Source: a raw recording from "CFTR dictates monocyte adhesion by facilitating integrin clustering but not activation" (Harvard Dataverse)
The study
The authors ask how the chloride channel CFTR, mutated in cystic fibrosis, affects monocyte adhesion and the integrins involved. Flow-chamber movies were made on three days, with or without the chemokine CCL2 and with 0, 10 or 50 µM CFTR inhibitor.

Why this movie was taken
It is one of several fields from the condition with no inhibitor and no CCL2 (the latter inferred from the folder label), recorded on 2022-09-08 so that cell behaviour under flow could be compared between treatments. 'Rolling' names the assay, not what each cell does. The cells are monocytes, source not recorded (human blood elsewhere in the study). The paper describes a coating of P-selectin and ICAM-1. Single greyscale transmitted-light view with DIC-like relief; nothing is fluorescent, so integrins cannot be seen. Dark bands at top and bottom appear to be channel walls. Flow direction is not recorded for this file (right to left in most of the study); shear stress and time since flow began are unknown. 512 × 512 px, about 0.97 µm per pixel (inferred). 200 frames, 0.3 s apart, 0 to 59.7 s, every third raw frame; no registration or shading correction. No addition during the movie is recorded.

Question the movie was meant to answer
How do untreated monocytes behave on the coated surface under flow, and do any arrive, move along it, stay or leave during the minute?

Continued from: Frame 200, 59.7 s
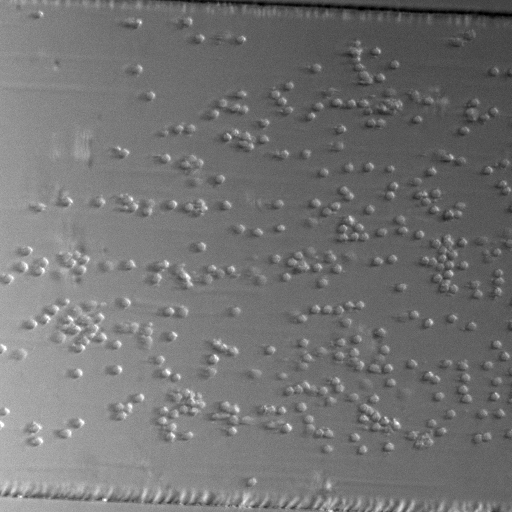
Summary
In leukocytes generally, fast P-selectin–PSGL-1 bonds support rolling under shear, and activated β2 integrins binding ICAM-1 support firm arrest. Here, most monocytes present at 0 s were already attached, and about half kept their places to 59.7 s. Isolated rolling cells usually moved at 1–3 µm/s (median about 1.6), with stops and sudden jumps (12.3, 28.2, 49.5 s), as expected when a few bonds fail and re-form.

Attached cells also slowed passing ones. Most newcomers that stayed came to rest near a held cell, more often just downstream (22.8, 26.1, 30.9 s) than upstream. This fits secondary tethering, and chains and clumps grew this way. Clumps were unstable: shear probably broke weak cell–cell contacts, so fragments tore off, lodged at the next held group and failed again. Near the lower wall, one large fragment did this repeatedly from 45.3 s and was probably swept out by 56.4 s. A second aggregate followed from upstream after 50.1 s; it too broke up, but its leading cluster stayed lodged from 57.6 s to the end. Arrival exceeded loss: cell number was steady for about 13 s, then rose by roughly half by the end.

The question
All four behaviours occur. Monocytes arrive (24.9, 33.0, 50.1, 59.4 s), roll or slip along the surface (7.2 s onward), stay (the same mid-channel cells at 0, 27.6 and 59.7 s) and leave (2.4–4.8, 42.0, 53.7 s). Holding is the commonest state: about seven in ten move less than 0.2 µm/s over any few seconds. Rolling singles and unstable clumps are the minority that redistributes.

The movie answers the behavioural question for this field, but not for the condition. In field 6, with the same treatment on the same day, only about one cell in seven kept its place over 6 s, against about seven in ten here, so local coating, flow or time since perfusion may matter as much as treatment. The mechanism is answered only partly. The movie cannot show whether integrins or many selectin bonds hold the cells, and one minute cannot establish permanent arrest. Absence of CCL2 does not exclude integrins, since P-selectin binding can activate β2 integrins in neutrophils (PMC9692129). Nor can one untreated field show what CFTR or CCL2 does; that needs several matched fields, counts and known shear.

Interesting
1. Newcomers favour held cells. Of 54 that stayed at least 1.8 s, 46 landed within about 25 µm of one: 27 downstream (median about 11 µm), 14 upstream, 5 level. This could be secondary tethering, shown for human monocytes through L-selectin and PSGL-1 (PMC6527602). I am confident of the clustering, less of the downstream bias, and unsure of the cause, since flow shielding or patchy coating could produce it. Cell-sized beads as obstacles and blocking PSGL-1 or L-selectin would separate these.

2. Large clumps repeatedly lodge, shed members and break free. Drag may rise with clump size faster than the number of substrate bonds. I am confident of the cycle and unsure of the cause. Tracking clump size against hold time at several shear stresses would test it.

3. Neighbours in the same group differ: some hold while others roll or release. This could reflect differing integrin activation, selectin-ligand density, monocyte subset or local coating. I am confident of the difference only. Live imaging with an activation-reporting β2 antibody, LFA-1 blockade, subset labelling and fluorescent coating would distinguish them.

